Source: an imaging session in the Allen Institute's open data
# A motor cortex neuron kept bursting, but its rewards stopped

For seven and a half minutes, one neuron in a mouse's motor cortex controlled a water spout. The mouse earned nine rewards in the first 20 trials and none in the last 13. That record suggests an animal that gave up, or a neuron that fell quiet. Yet the neuron produced 14 bursts up to the last reward and 12 more in the three minutes after it.

The clearest change was that the cell's resting glow faded by 16%. Early on, flicker in that glow, probably random, had pushed the spout part of the way, and the bursts did the rest. As the cell dimmed, this help was withdrawn. The session therefore shows a small patch of cortex with no detectable learning, and shows how loosely a reward can be tied to the activity it is meant to reinforce. It also caught a surprise: the strongest activity in the patch came late, without any water, and was dominated by a cell that had been almost silent for six minutes.

## The circuit and the task

Layer 2/3 of motor cortex combines input from sensory cortex, the thalamus and its own neighbouring cells, and passes the result to the deeper neurons that project to the brainstem and spinal cord. A brain–computer interface gives one of these upper-layer cells an artificial output. The animal must discover which of its many internal states brings water, and then produce that state again. This is the credit assignment problem in a very simple form, because the experimenter knows which cell deserves the credit.

The mouse was a head-fixed female, nearly six months old, resting in a tube. Twenty-three hand-picked cells were followed about 19 times a second, 125 micrometres deep in primary motor cortex, near the top of layer 2/3. She carried the red calcium indicator jRGECO1a, which in these mouse lines labels mainly excitatory pyramidal neurons (Dana and colleagues, PLoS One, 2018). The cells are presumed to be of that kind. She had also been prepared for imaging noradrenergic axons, but no signal here can be attributed to them. Activity is given as the percentage by which a cell brightened above its own resting level at that time, and includes some glow from surrounding axons and dendrites.

Each trial began with a tone. Whenever the chosen cell, the conditioned neuron, was brighter than a fixed threshold, the spout could step towards the mouth, and it stepped faster the brighter the cell became. Eleven steps, about 7 millimetres, within ten seconds made water available for a lick. Licks registered only when the spout was close enough to touch. The spout's steps followed this one cell's brightness within about a tenth of a second throughout the session. There were 33 complete trials. They were the first of the day with this neuron in control, and the mouse's earlier training is unknown.

In other mice this task is learned within minutes. The conditioned neuron increases its activity more than its neighbours do, and the success rate rises over about 40 trials (Daie and colleagues, bioRxiv preprint, 2026). That study set the threshold at the cell's median brightness, whereas here it began about 45% above rest. The six findings below come from one mouse in one session that took a different course.

## 1. The conditioned neuron burst on its own schedule

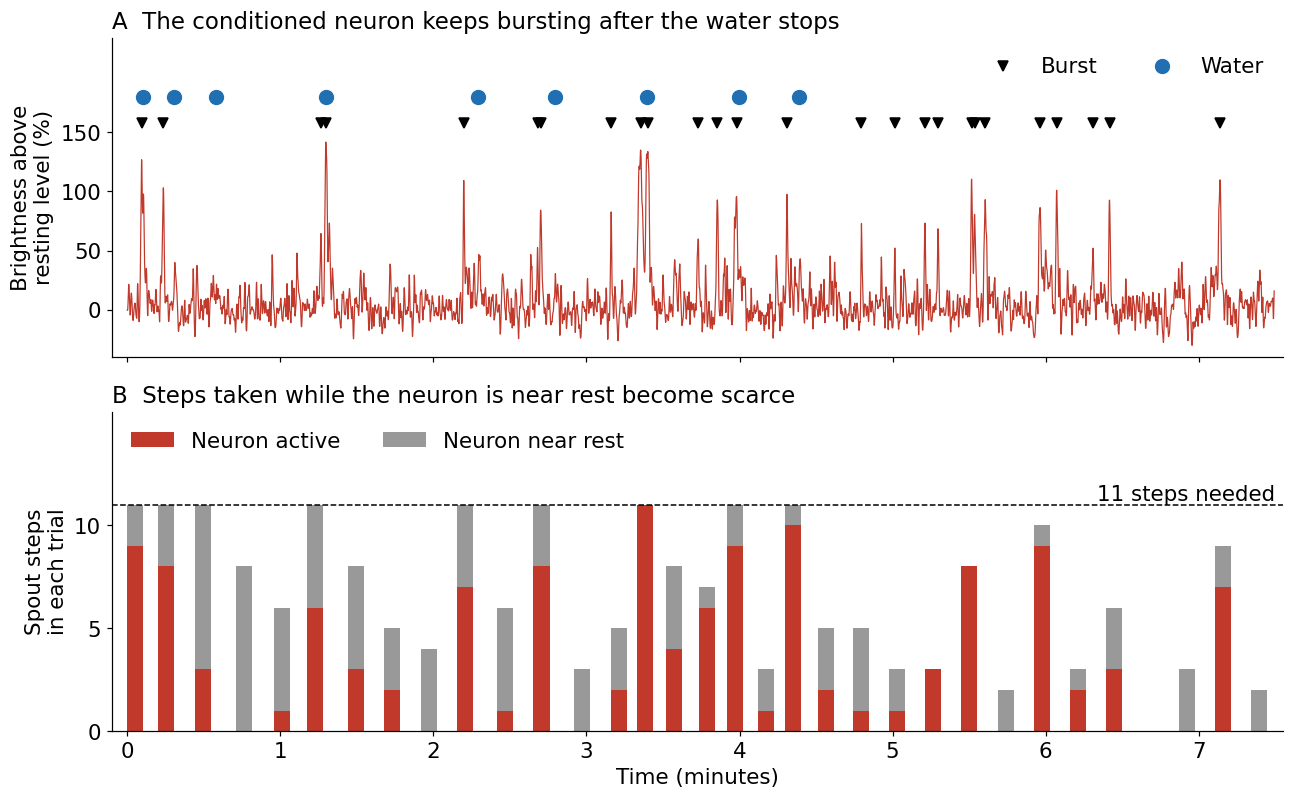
The conditioned neuron was quiet most of the time and produced 26 clear bursts, about three and a half a minute (panel A). A typical burst raised its brightness by 93%, with a range of 52% to 142%, and stayed above half its peak for 0.6 seconds. The indicator's signal halves in under 0.2 seconds (Dana and colleagues), so a burst was probably a short train of spikes.

The bursts showed little regard for the task, though so few could hide a weak preference. Twenty of the 26 fell while the spout was free to move, close to the 17 expected by chance. The tone drew no immediate response. Sliding the neuron's whole activity record to random positions against the trials would have earned six or seven rewards, against seven in a simulation with the true timing.

Nor did the neuron grow steadily more active. Its average signal in the ten seconds after the tone was 9%, 10% and 8% above rest in the first, middle and last groups of eleven trials. The bursts in those thirds numbered 5, 10 and 11, which hints at an increase, but the rise disappeared when smaller events were counted too. Meanwhile the rewards went from five to four to none.

The cell may have looked more promising than it was. In a 25-second preview just before it was chosen, it spent 30% of the time above the eventual threshold, against 8% in the first eleven trials. It never matched that preview again. The likeliest reading is that it was picked during an unusually busy spell and then returned to its ordinary habits, driven by inputs with little link to the trial.

## 2. Five of the nine rewards were triggered while the neuron was near rest

A burst was rarely enough on its own. Bursts within a trial typically moved the spout three or four steps, and at most nine, of the eleven needed. Much of the remaining distance was covered while the neuron was doing very little. Of all 221 steps, 94, or 43%, came when the surrounding half second of its signal averaged less than 20% above rest (grey in panel B).

The probable source is the graininess of light. These cells were dim, and the conditioned neuron's brightness flickered by about 30% from one image to the next. The flicker was almost independent between cells, as expected when few photons are collected. One lucky image could cross the threshold and trigger a step. Resting flicker alone would have supplied about 5.6 steps per trial in the first third of the session, half the journey, although it would almost never have completed one. Isolated spikes too small to detect may be hidden within it.

Bursts still mattered, as the task was built to ensure. Eight of the 17 trials with a burst were rewarded, against one of the 16 without. But the order of events was often unhelpful. Only three rewards arrived during a large burst, and one about a second after a burst. In the other five, the final step came with the neuron near rest, and it rose to about 30% only as drinking began. Four of those followed the last burst by 4.3 to 5.6 seconds, and one came in a trial with no burst at all. Only 30% of the travel in rewarded trials occurred in the final second, whereas most of it did in the mice studied by Daie and colleagues.

This could matter for plasticity. In the usual account of reward learning, recently active synapses carry a brief chemical tag, and a reward signal strengthens whichever synapses are still tagged. Water that arrives five seconds after a burst may reinforce something else. That explanation is a guess here, since nine rewards might have been too few to teach the circuit even with perfect timing.

## 3. Dimming can account for most of the decline in performance

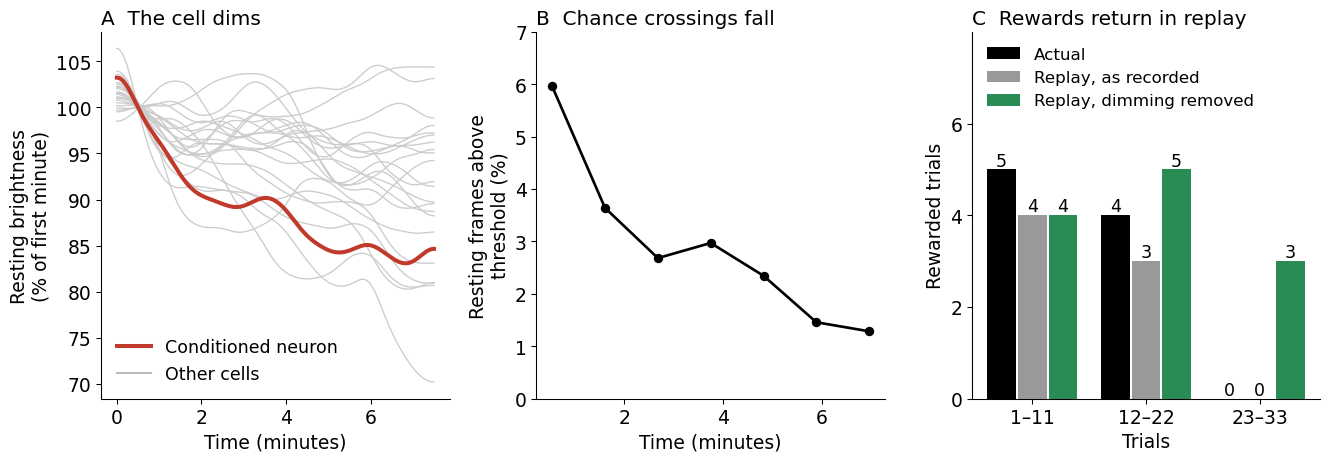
Between the first and last minute the conditioned neuron's resting brightness fell by 16%, while the threshold stayed where it was. The fading was widespread. Twenty-one of the 23 cells dimmed, and the median change was a loss of 8% (panel A).

A small loss of brightness has a large effect on rare threshold crossings. In the first minute, about 6% of the neuron's resting images exceeded the threshold. In the last minute, fewer than 1.5% did (panel B). Steps taken near rest fell from 4.7 per trial to 2.4 and then 1.5 across the thirds of the session. Steps taken while the neuron was active changed less, from 3.6 to 4.9 and then 3.0.

Replaying the recorded signal through a model of the spout, fitted to these trials, reproduced the outcome of 31 of the 33, including the run of failures at the end. With the resting level held at its first-minute value, the same activity earned three rewards in the last eleven trials (panel C), or five to six if the bursts were also scaled up to make good the fading. With dimming removed, the spout travelled at least eight steps per trial in every third of the session. The real one fell from 8.4 to 4.5. A replay cannot say how the mouse would have responded to the extra water, and much of the restored travel was itself flicker.

The cause was probably optical. The image grew steadily less like its starting reference, and individual cells changed by anything from a 28% loss to a 4% gain. That pattern suggests a slow shift of focus, perhaps with some bleaching. A real fall in steady background firing cannot be excluded.

Some evidence does point to a waning circuit. The four largest bursts all came in the first three and a half minutes, and the final minute held only one burst. But the mouse collected all nine rewards within 0.3 seconds of the spout's arrival, and she still touched it on two of the three late trials when it came close. Lost interest cannot be ruled out, but it is not needed to explain the failures.

## 4. The bursts came with a wider stir, possibly a movement

The conditioned neuron did not burst alone. During its 16 bursts that were at least two seconds from any contact with the spout, the other cells brightened by an average of 5 percentage points above their usual level. One partner cell rose by 23 points. Only this partner stood out from the glow shared by the whole field, so the smaller rises may belong to surrounding axons and dendrites. The partner's response did not grow with the size of the burst, which argues against light simply spilling from one cell to the other. Together, the other 22 cells predicted 19% of the second-to-second variation in the conditioned neuron, on stretches of the session set aside for testing.

The brain also tended to move at these moments. Half the bursts, 13 of 26, coincided with a jolt, meaning a brief drop of more than 10% in how well the image matched its reference. Chance would give about four. The link was largely confined to the rewarded part of the session: jolts accompanied 11 of the first 14 bursts but only two of the last 12. Sideways shifts from one second to the next averaged 0.67 micrometres around bursts, against 0.47 overall.

Movement of the tissue is unlikely to have created the bursts. The shifts were tiny beside a cell body, about two thirds of the jolts passed without a burst, and the measured motion predicted only about 6% of the variation in the neuron's signal. Motion was sampled only once a second, and not in depth, so it cannot be wholly dismissed.

One interpretation is that the neuron often fired when the mouse fidgeted or braced herself, and that the same act nudged the brain. Signals related to movement, including movements that a task does not require, are widespread in the mouse brain and especially strong in motor regions (Wang and colleagues, Nature Neuroscience, 2025). A brief rise in arousal would fit too, and there was no video to tell the two apart. Either way, the spout was listening to a cell that probably shared its drive with at least one other.

## 5. Water recruited an early cell and a late cell, while the tone recruited none

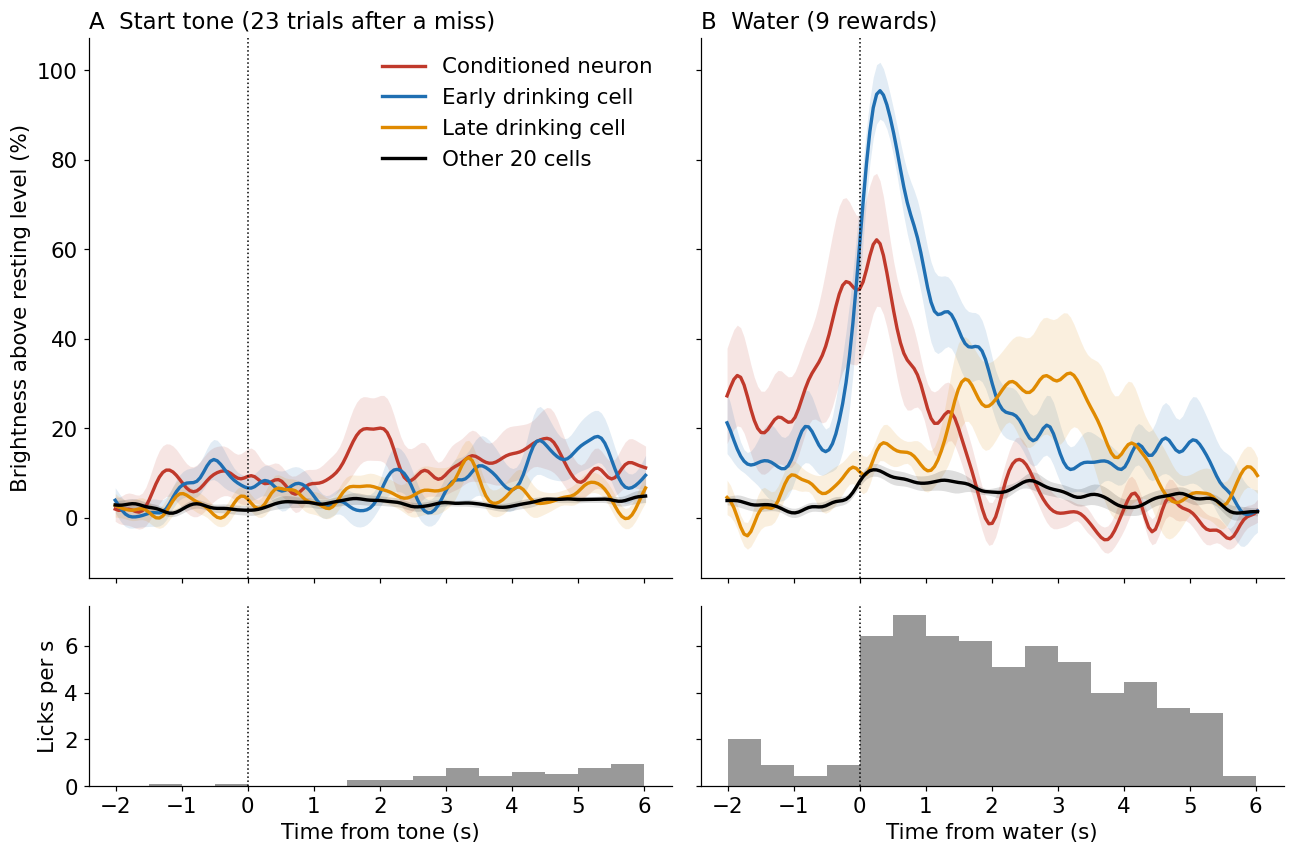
The start tone left these cells unmoved (panel A; shading shows the standard error). On the 23 trials that followed a miss, and so were free of leftover drinking, no cell responded reliably in the first second. The average change was under 1 percentage point. This may reflect the hand-picked sample, since Daie and colleagues found many tone-responsive neurons and deliberately avoided conditioning them. Even in the last second before water, when the conditioned neuron was often active, the other cells as a group stayed at their usual level.

Drinking was different (panel B). Nine of the other 22 cells clearly brightened in the three seconds after water, and two more were borderline. The group averaged 10% above rest, against 4% over the whole session. At least eight of the responses survived allowance for brain motion, and seven stood out from the glow shared by the whole field.

One cell marked the start of drinking on all nine occasions. Its average response peaked 0.3 seconds after the water, and single responses reached 87% to 141%. It then faded much faster than the behaviour did. Its signal fell from 80% in the first second to 11% in the fourth, while licking slowed only from 6.9 to 4.7 licks a second.

A second cell joined in late, peaking 1.5 to 4.1 seconds after the water. It was close to all-or-none, reaching 83% to 139% after four rewards and staying below 40% after the other five. The mouse licked about as much in both cases, and six of the cell's 11 transients came outside drinking, so it may have followed some optional act, such as a change of posture. The task also scheduled a period of blue light at about this time. Whether any was delivered is unknown, and the cell ignored the same period after misses.

The overall pattern held steady. Cells that responded most to the first four rewards also responded most to the last five, with a correlation of 0.94, or 0.85 without the dominant early cell.

Motor cortex is known to respond to reward, and its pyramidal neurons can lose that response over a week of training (Lee and colleagues, eLife, 2022). The early cell here may not be a reward cell at all. It began to rise around the first contact with the spout, and half of its 26 transients occurred with no contact nearby in time. Unrewarded touches raised it to under 20%, against more than 70% for rewarded ones, though those bouts were much shorter. A signal for starting a vigorous mouth movement, whether or not the tongue reached the spout, would explain this as well as a signal for water.

## 6. A nearly silent cell dominated the strongest activity of the session

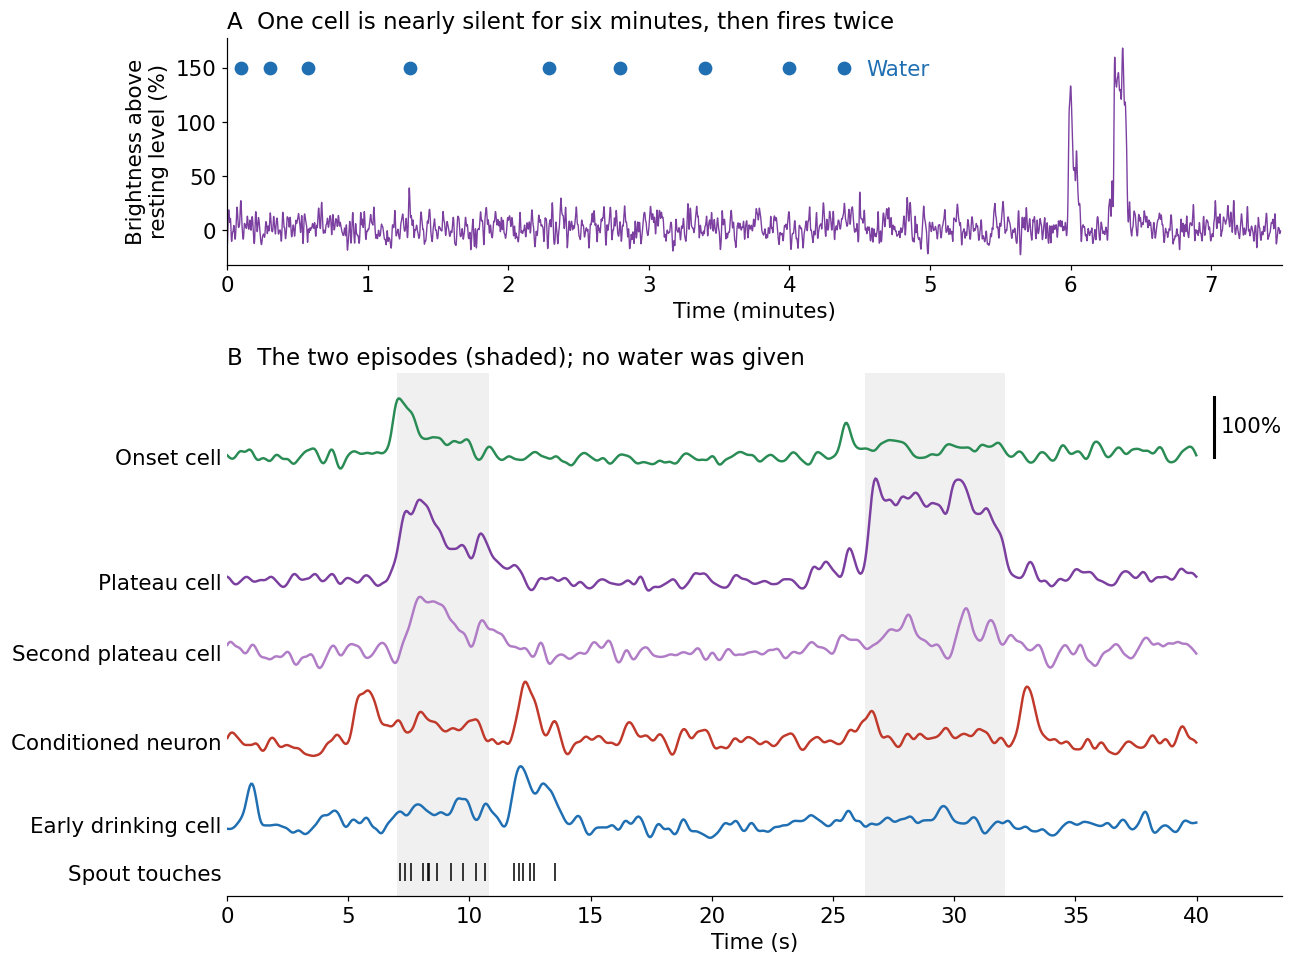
Most of these cells were rarely detectably active. The conditioned neuron and the early drinking cell had 26 clear transients each, the late drinking cell had 11, and no other had more than seven. Pairs of cells were weakly correlated, at 0.13 on average, and below 0.1 outside drinking and the events described next.

One cell did almost nothing for six minutes and ignored the water (panel A). Then it produced two plateaus, about 19 seconds apart, lasting 3.8 and 5.8 seconds. They averaged 86% and 132% above rest and peaked at 173%, the largest signal from any cell. Three other cells were also more active in both episodes than in any other five seconds of the session. The field as a whole rose to 26% and 20% above rest, or 22% and 14% without the plateau cell, against 10% during drinking.

The two episodes had a similar structure (panel B). The same onset cell fired at or just before the start of each. The conditioned neuron burst shortly before the first, was only modestly active during the plateaus, and burst just after each one ended. Across cells, the episodes resembled each other, with a correlation of 0.79. They differed from drinking chiefly in which cell dominated. Without the plateau cell and the early drinking cell, they still matched each other at 0.64, but the first also resembled drinking, at 0.50, against 0.23 for the second.

Each episode began with a jolt. The image match fell by 32% at the first, one of the three largest drops of the session, and by 19% at the second. But it recovered within about two seconds while the plateaus carried on, and some cells hardly changed, so displaced tissue alone is a poor explanation.

During the first episode something touched the spout 11 times in an irregular rhythm, at about half the rate of drinking. During the second, the spout was too far away to register licks. A bout of grooming or other body movement is a plausible guess, but two events without video cannot establish it. They do show that a cell which looks silent for minutes can still be strongly driven.

## What this patch of cortex shows

In these few minutes, the cells followed drinking, and perhaps other movements, far more than the start of a trial. The conditioned neuron burst with one clear partner, about a third of the cells answered drinking, and an overlapping set joined two unexplained episodes. None responded to the tone. Whether running changes these cells, or whether closer cells are more alike, cannot be said, because the mouse had no wheel and the cells' positions were not available.

Learning would presumably have required the circuit to call up the conditioned neuron's bursts after the tone. It received nine rewards to work from, five of them triggered while the crucial neuron was near rest, and then a similar level of activity ceased to pay. The session gives no reason to think that this neuron could not have been trained.

